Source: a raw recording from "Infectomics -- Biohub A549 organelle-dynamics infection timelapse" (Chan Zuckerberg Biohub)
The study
Live A549 human lung adenocarcinoma cells carrying a fluorescent organelle reporter and a viral-infection sensor were filmed on Mantis, a combined label-free and light-sheet microscope. The collection was made to follow organelles over time with and without flavivirus infection. With this marker there are nine Zika fields (well B1) and nine uninfected fields (well A1); fields of one well can overlap, so they are not independent replicates.

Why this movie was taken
It is one Zika field (MOI 5), not chosen for what it shows. Top panel: fluorescence, green = SEC61B (endoplasmic reticulum), magenta = mCherry infection sensor. From general knowledge, not the record, such sensors are anchored in the endoplasmic reticulum and move into the nucleus once cut by the viral protease. Bottom panel: label-free phase of the same field, one plane. 55 frames, 30 min apart, 3 to 30 h after infection (first-frame time taken from the archive's 'hours post perturbation'); 0.186 µm per pixel. Fluorescence is a projection that may not span the whole cell depth, shown at gamma 0.7 with fixed contrast; the brightest parts can saturate. Bleaching, drift and focus are uncorrected.

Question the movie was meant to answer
Do the endoplasmic reticulum, the sensor signal and cell shape change over these hours in Zika-exposed cells, and if so when, where and in which cells?

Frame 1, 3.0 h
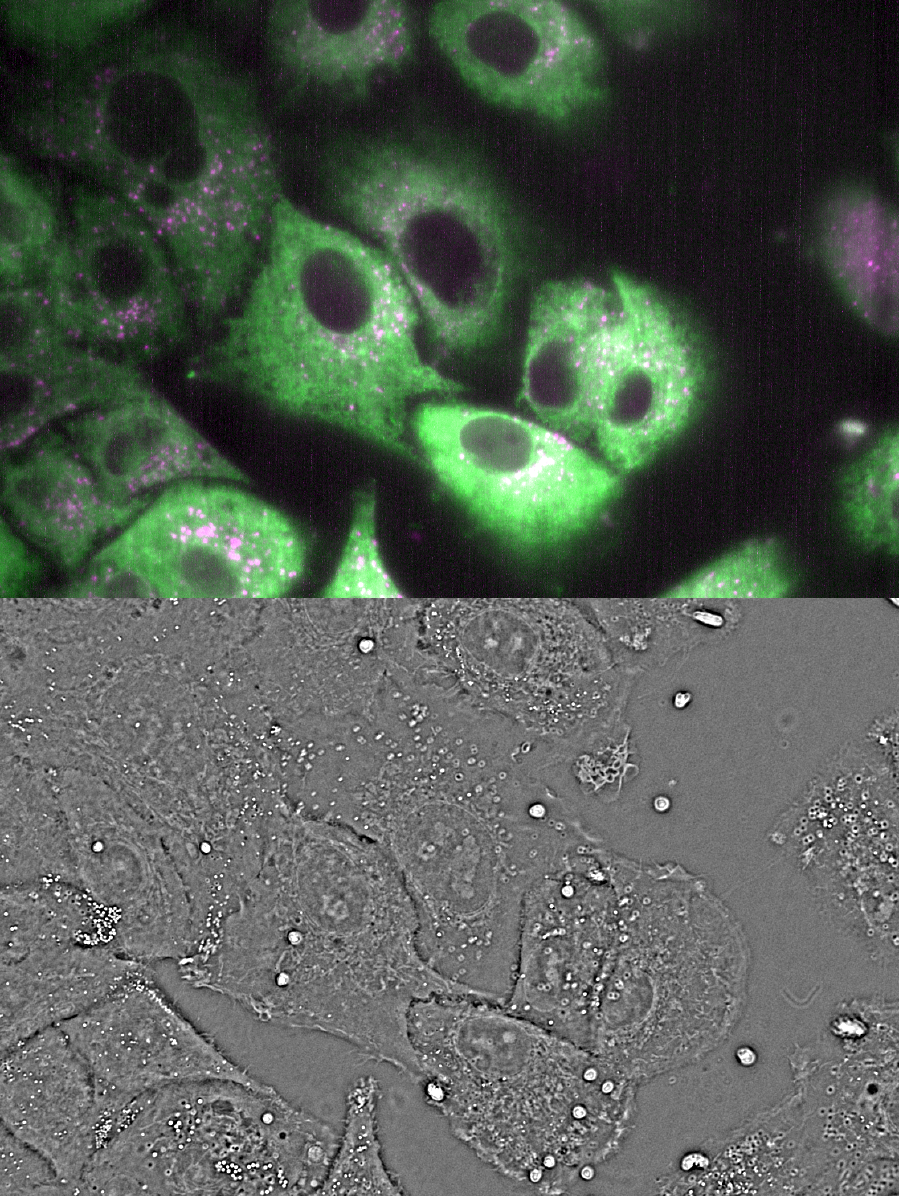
These A549 lung epithelial cells have an intact endoplasmic reticulum (ER) and little sign that the viral protease is active yet. The ER is a continuous membrane system running from the nuclear envelope to the cell edge. SEC61B, a subunit of its protein-import channel, fills the cytoplasm as a fine mesh, densest beside the nucleus and thinner toward the spread margins. Its brightness differs greatly between neighbours, most likely from unequal reporter expression and cell thickness.

Zika depends on this organelle: in other work its polyprotein is made and cleaved at ER membranes, which the virus then remodels into replication compartments. The sensor should report that cleavage by moving mCherry into the nucleus. Here nuclei are mostly dark, and the sensor sits largely in perinuclear puncta, perhaps lysosomes or aggregates holding acid-resistant mCherry, so puncta alone do not indicate infection. The brightest SEC61B cell has a greyish nucleus, probably ER signal from above or below it. One cell at the far right edge shows diffuse sensor with little SEC61B; its nucleus is not resolved, so I cannot call it infected.

Phase shows flat, attached cells with clear nucleoli and many small vesicles or droplets. At 3 h, entry and first translation are probably under way, though neither is visible. The test is which cells later gain nuclear sensor, and whether their ER and shape change with it.

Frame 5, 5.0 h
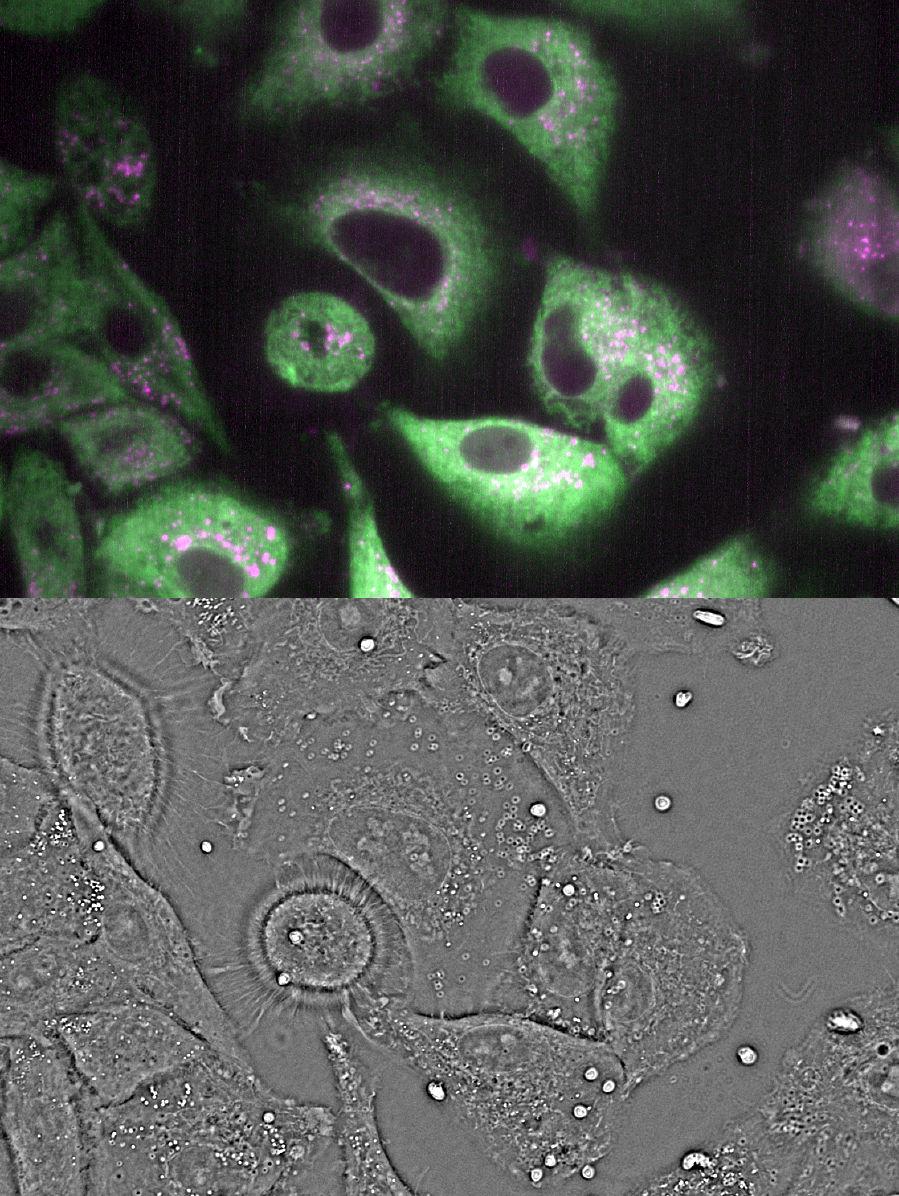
Two well-spread cells, the central one and the large dim one at upper left, have abruptly rounded up, most likely to enter mitosis. Both were still flat at 4.5 h, so each contracted within a single 30 min interval. Phase shows radial retraction fibres still tethering them to the area they had covered, with smooth outlines and no blebbing. Their large dark nuclei are gone: SEC61B now fills most of the central cell around a small irregular gap, with sensor puncta gathered beside it. That fits nuclear envelope breakdown, with ER excluded from chromosomes or spindle, but DNA is unlabelled. Detachment or early death remains possible; re-spreading as two daughters would settle it.

Infection is a poor explanation for rounding this early and sudden, and neither cell showed nuclear sensor beforehand. Elsewhere nuclei stay mostly dark to mCherry and the ER keeps its perinuclear density, while cells migrate and nuclei deform, as in the kidney-shaped nucleus of the touching pair. Protease activity therefore remains undetected.

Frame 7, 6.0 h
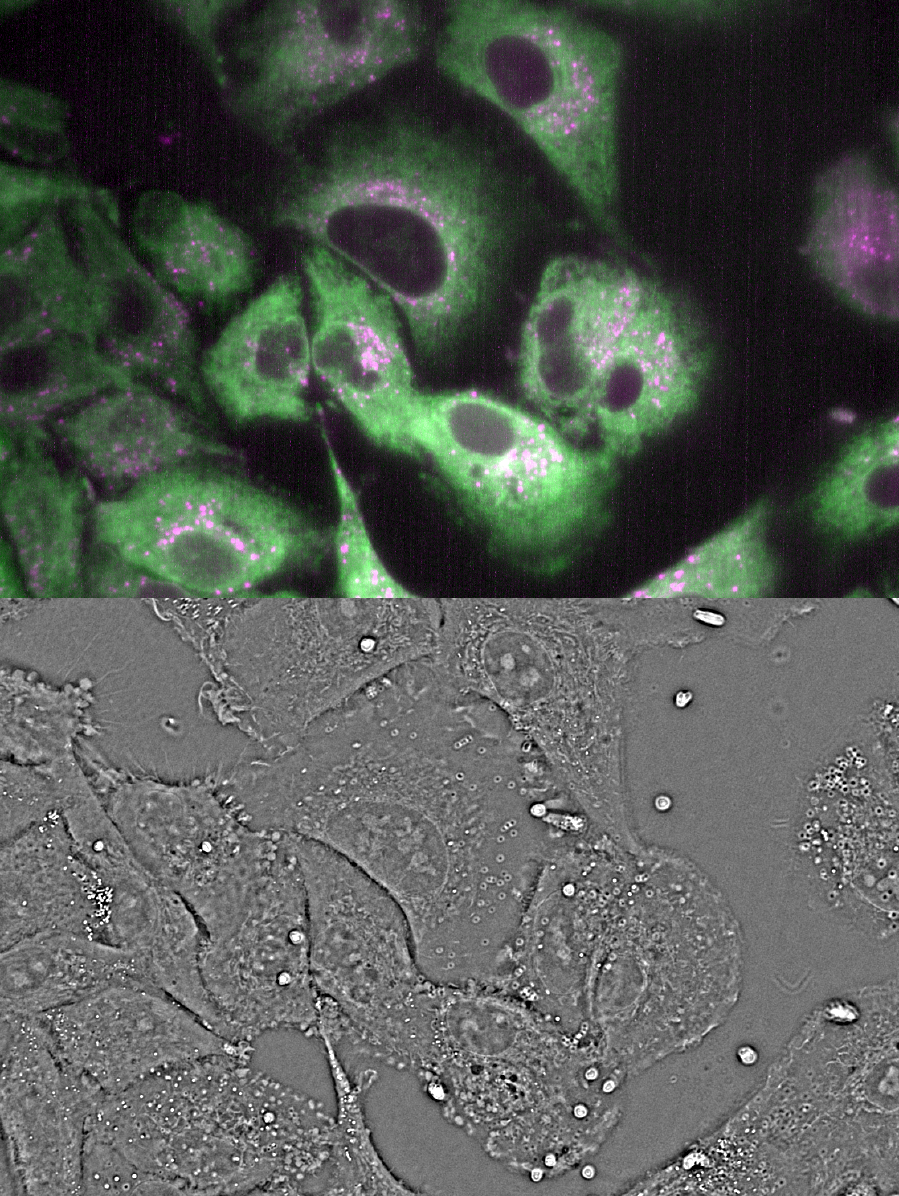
Both rounded cells have divided, which settles the earlier question in favour of mitosis over detachment or early death. The central cell had already split into two flattening daughters by 5.5 h, so chromosome separation, cleavage and the start of re-spreading fit within one 30 min interval. By 6.0 h each daughter has a larger, still lobed nucleus outlined by SEC61B, as expected when ER membranes rebuild the envelope around decondensing chromosomes. The upper-left cell also yields two smaller cells, still compact at 5.5 h and flatter by 6.0 h, with small blebs at the edge of the outer one.

The central daughters did not share the sensor puncta equally: the right one holds a dense juxtanuclear cluster, probably vesicles regathering near its centrosome. Mitosis mixes nuclear and cytoplasmic contents, yet neither new nucleus retains diffuse mCherry, so I see no cleaved sensor here.

The kidney-shaped nucleus is now pinched into two lobes, without cell rounding. Zika exposure has not blocked division by 6 h, though these cells may not be infected.

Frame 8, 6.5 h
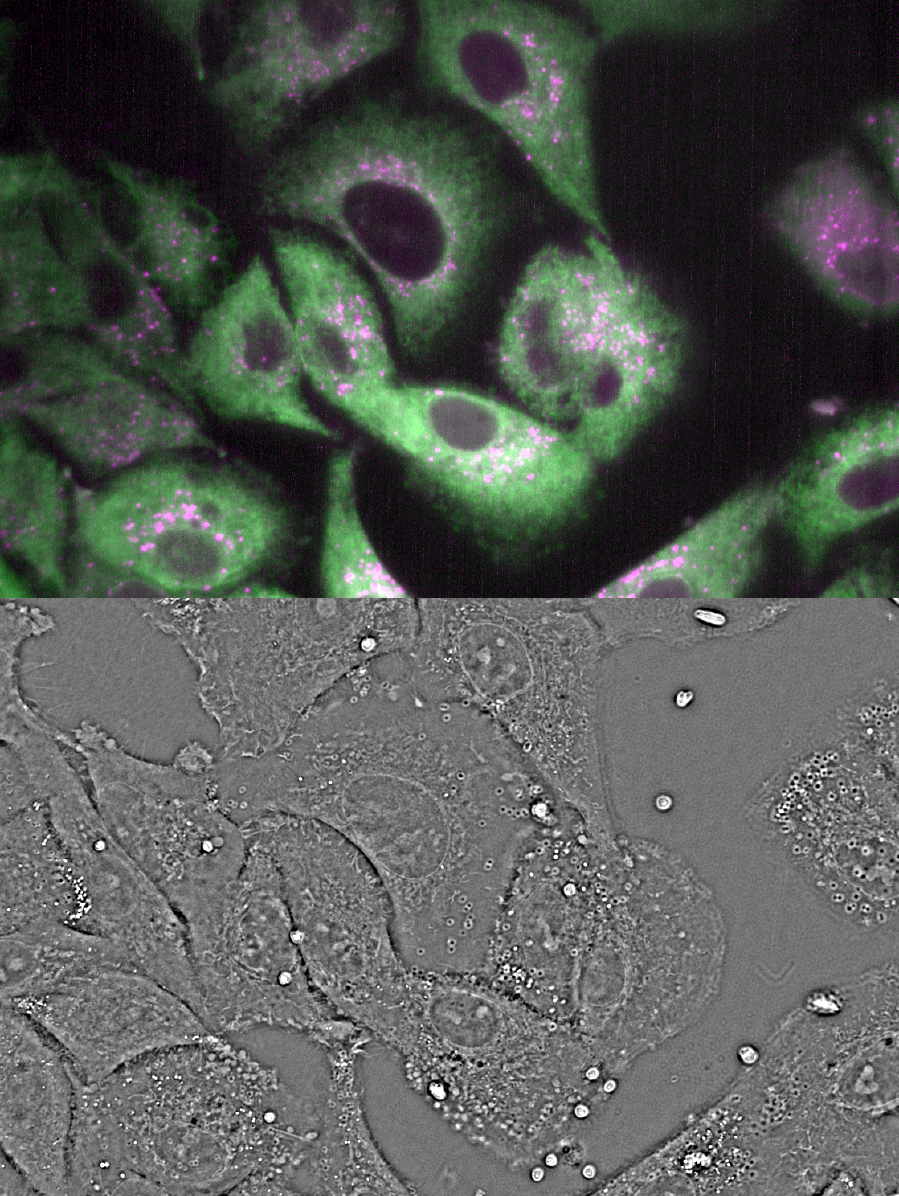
The daughters of both divisions are settling back into interphase shape, with no sign of viral protease. The central pair elongates: the left daughter grows pointed ends, probably as actin-driven protrusions form new adhesions, and the right one stretches along its large neighbour. Its tight sensor cluster has loosened into puncta spread along one side of the nucleus, so that gathering was transient, as when endosomes and lysosomes redistribute along interphase microtubules. The outer upper-left daughter also flattens. Below the pair, another cell's thin process has become a broad, blunt protrusion.

In the touching pair, the left partner looks narrower and more granular in phase, and SEC61B now blurs its lobed nucleus. It has probably thickened, raising ER over the nucleus; a real nuclear change is less certain.

The right-edge cell's nucleus is now partly resolved and not clearly brighter in sensor than its cytoplasm. Its diffuse mCherry therefore looks like high expression or spread-out sensor rather than nuclear entry.

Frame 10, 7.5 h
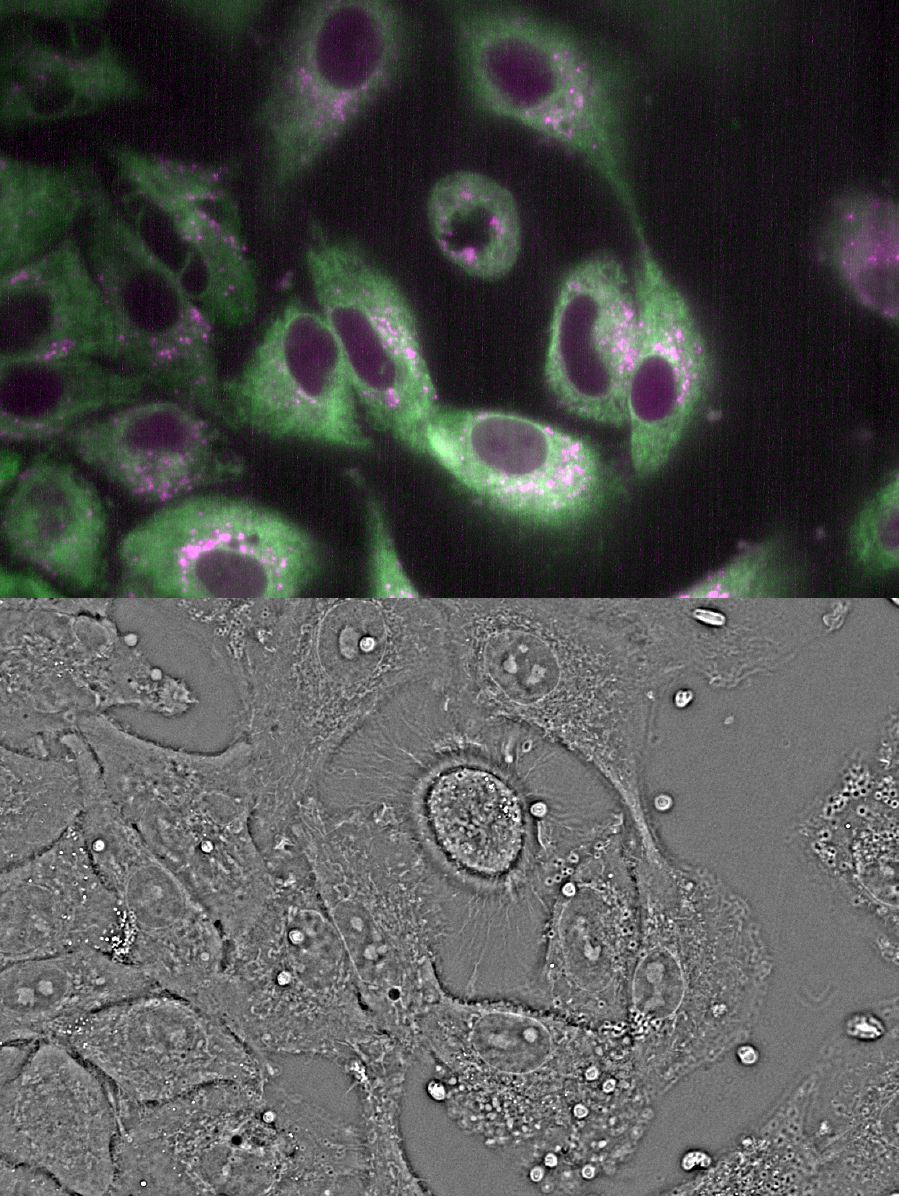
The broad cell above the central daughters has entered mitosis, the third entry in this field. It was still flat with an intact, very large nucleus at 7.0 h, then contracted within 30 min to a compact oval, leaving a halo of retraction fibres over its former footprint. SEC61B now rings an irregular central gap edged by sensor puncta, as expected once the nuclear envelope breaks down and chromosomes and spindle exclude membranes.

The two earlier divisions re-enter interphase differently. The central daughters' nuclei have enlarged and smoothed, with nucleoli visible in phase. The upper-left daughters rebuild fragmented nuclei: the inner one holds a row of dark compartments parted by SEC61B-lined septa, and the outer one at least two. Their parent already had a lobed nucleus with a small satellite compartment at 3 h, so a pre-existing nuclear abnormality or uneven chromosome segregation is likelier than infection, though DNA is unlabelled.

Many nuclei carry a faint, even sensor tint, but their outlines sharpened together, so a focus shift clearing overlying ER explains it better than synchronous viral cleavage. The same shift weakens my suggestion that the touching pair's left partner had thickened; its nucleus is now one smooth curved body.

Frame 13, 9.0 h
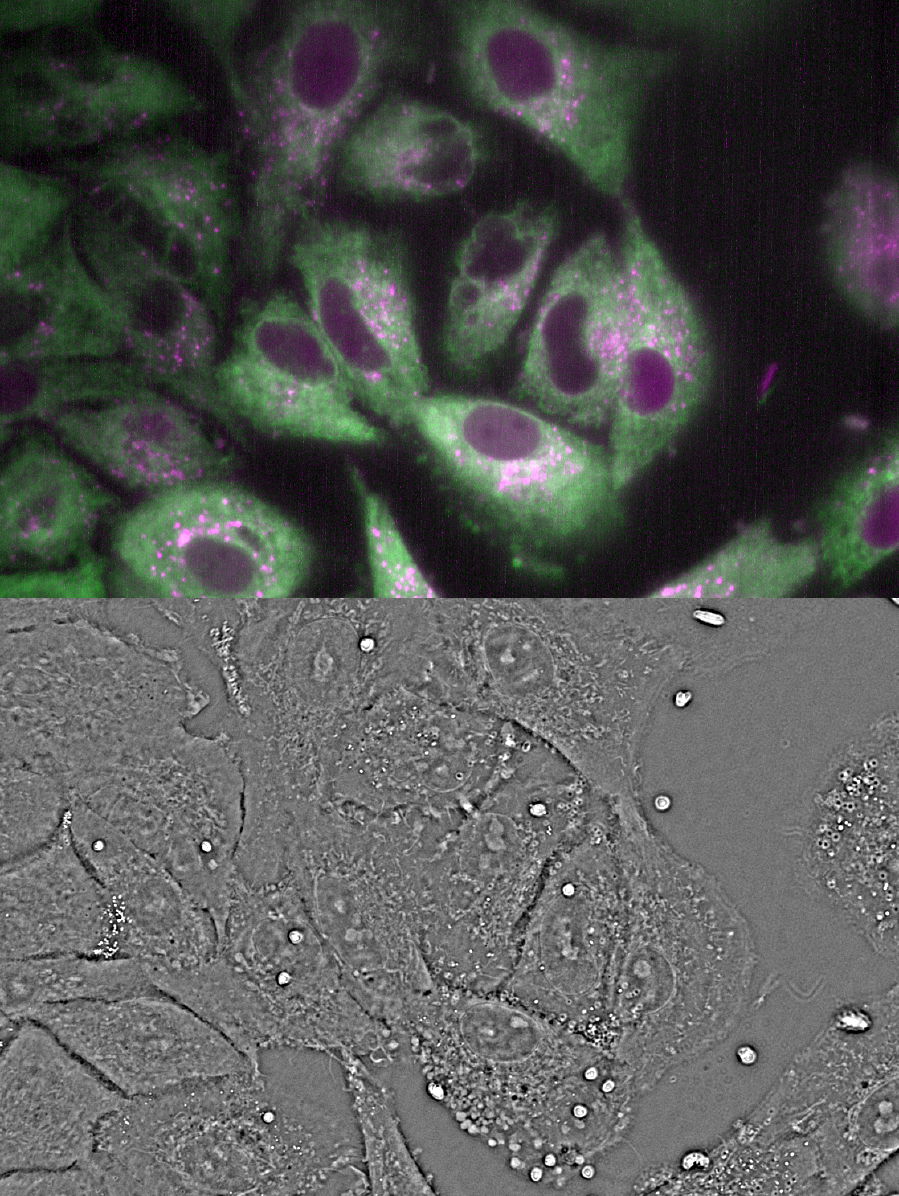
The third mitosis is complete, and the first selective rise in nuclear sensor may be under way. By 8.0 h the cell had split into two blebbing daughters, each with a sensor cluster on the side away from its sister, probably vesicles gathered at the inherited centrosome. Both flatten by 8.5 h, still joined by a thin SEC61B-positive strand, likely the intercellular bridge. By 9.0 h they have re-spread across much of the vacated footprint and the clusters have loosened. SEC61B outlines larger, lobed nuclei; a small separate ER-lined compartment in the lower daughter could be a nuclear lobe, micronucleus or vacuole.

In the touching pair, the right partner's nucleus has become progressively richer in mCherry while the left partner's stays dark. A uniform focus shift explains that contrast poorly, so early protease cleavage is possible. The lower right-edge cell's nucleus is also brighter. Neither cell shows clear ER reorganisation or rounding, so persistence must decide.

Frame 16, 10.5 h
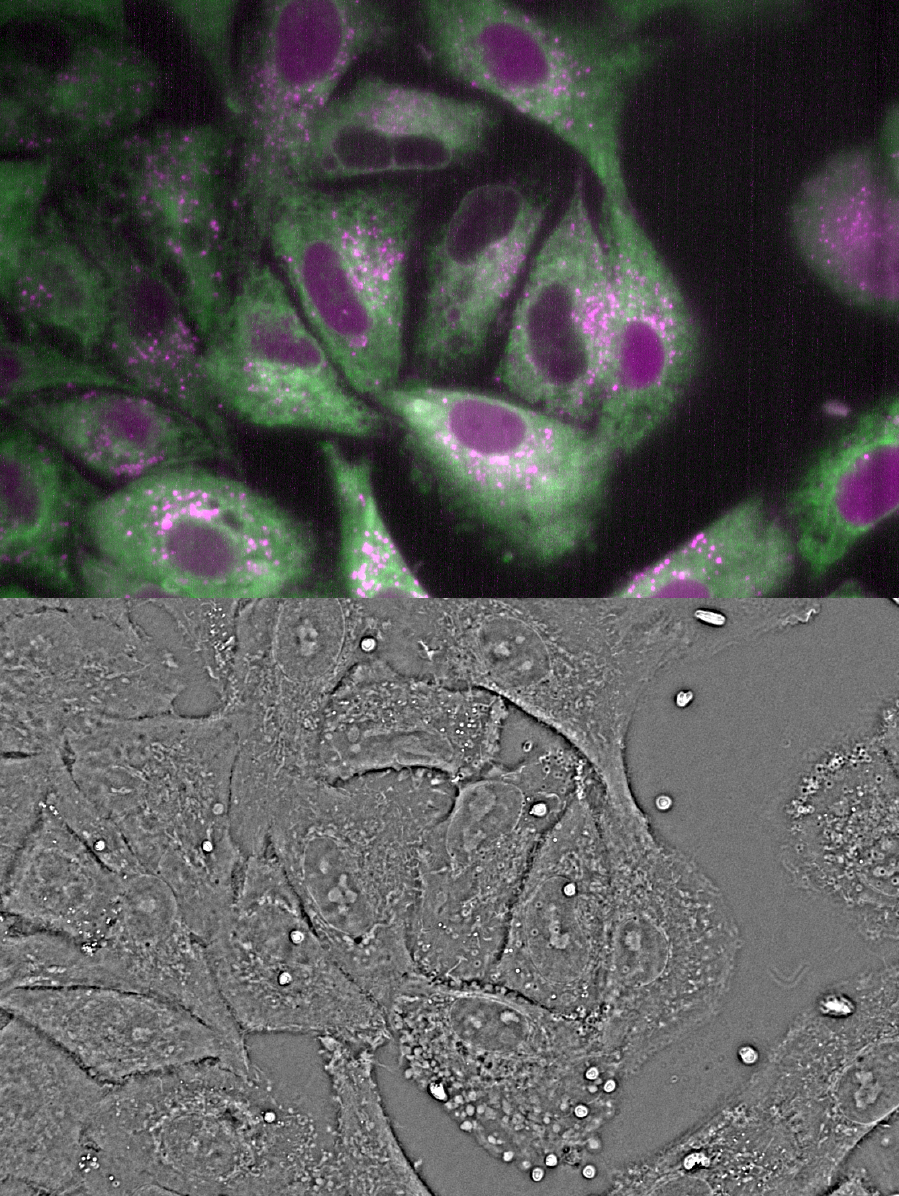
The right partner of the touching pair is increasing its nuclear mCherry, which strengthens the case for early viral protease activity. Its nuclear signal rises by about 40% between 9.0 and 10.5 h while its left partner's does not rise, so neither a passing focus shift nor uniform bleaching explains the contrast. The two central sisters and the cells at the top begin a smaller rise over the same hours, and the lower right-edge cell's nucleus brightens too. These cells stay spread, with a fine SEC61B mesh and no obvious perinuclear condensation, so any cleavage precedes ER remodelling visible at this resolution. Higher sensor expression or virus-independent release of mCherry remains possible.

A fourth division takes place at the left edge: a cell is rounded at 9.5 h, one small sensor-poor daughter lies inside the field at 10.0 h, and it is flattening by 10.5 h.

The third division's daughters are still rebuilding their nuclei. The lower one's main nucleus becomes a smooth oval with one small compartment left nearby, whereas the upper one's is split by a thin SEC61B-positive septum. Lobes, micronuclei or, for the small ones, vacuoles could fit; missegregation is possible, but unlabelled DNA leaves this open. Their nuclei remain low in mCherry.

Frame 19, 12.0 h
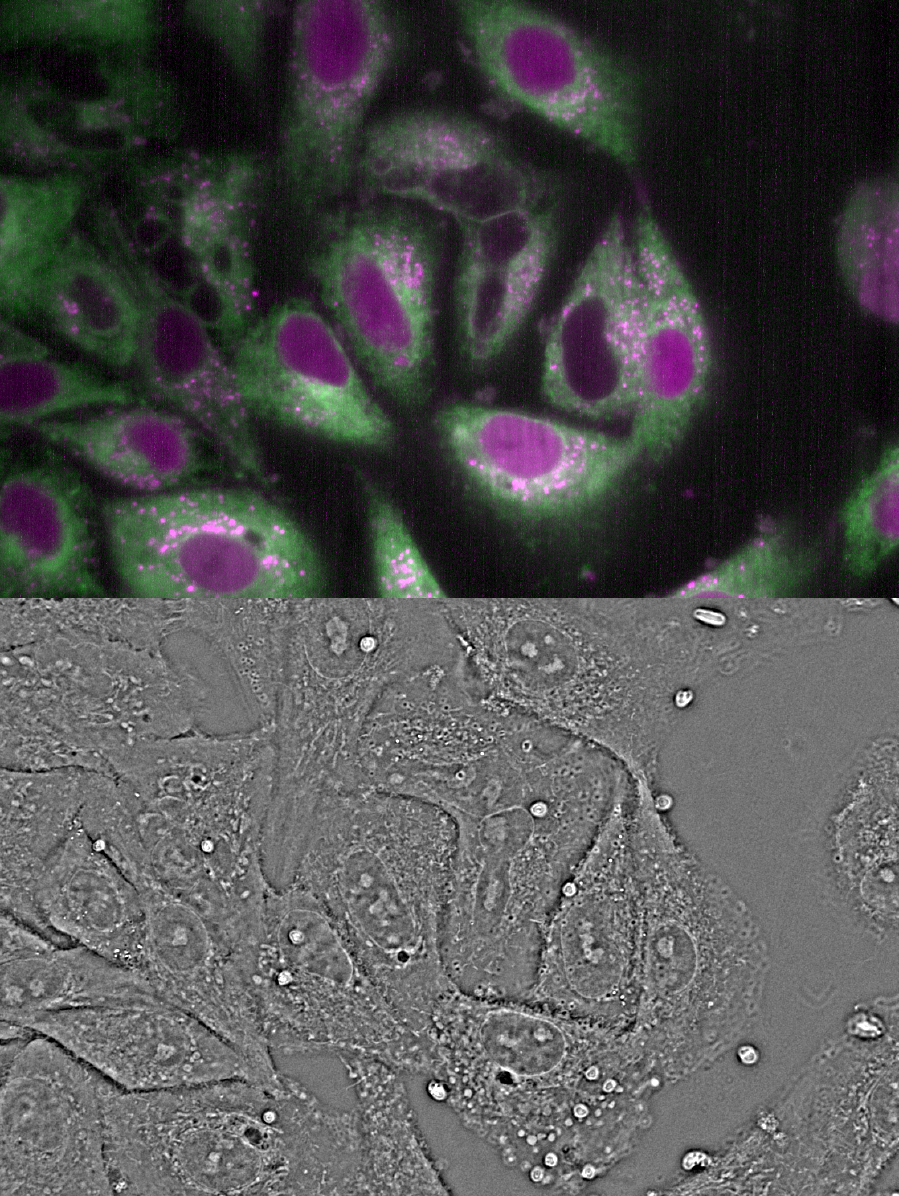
Protease activity is probably spreading to more cells. Between 10.5 and 12.0 h nuclear mCherry climbs by roughly a fifth or more in the touching pair's right partner and the brightest SEC61B cell, and also rises in the two central sisters and both cells at the top. The left partner stays flat and dark, as do the third division's daughters, so the differences between cells are real. Thin ER margins fade over the same time, probably a focus change, which makes nuclei look purer; it does not account for a sensor rise that began earlier and continues smoothly. Phase shows the brightest cell still spread, so its apparent perinuclear ER condensation is not evidence of retraction or remodelling. Infection stage, sensor expression or time since mitosis could explain who gains sensor.

The third division's daughters have not settled into simple nuclei. The lower daughter's smooth oval stretched by 11.5 h and now appears as two SEC61B-bounded compartments, with nucleolus-like bodies in phase, favouring nuclear lobes over vacuoles. Its earlier smoothness was therefore not lasting. The daughters now touch again, perhaps squeezing the nuclei, though defective segregation remains possible.

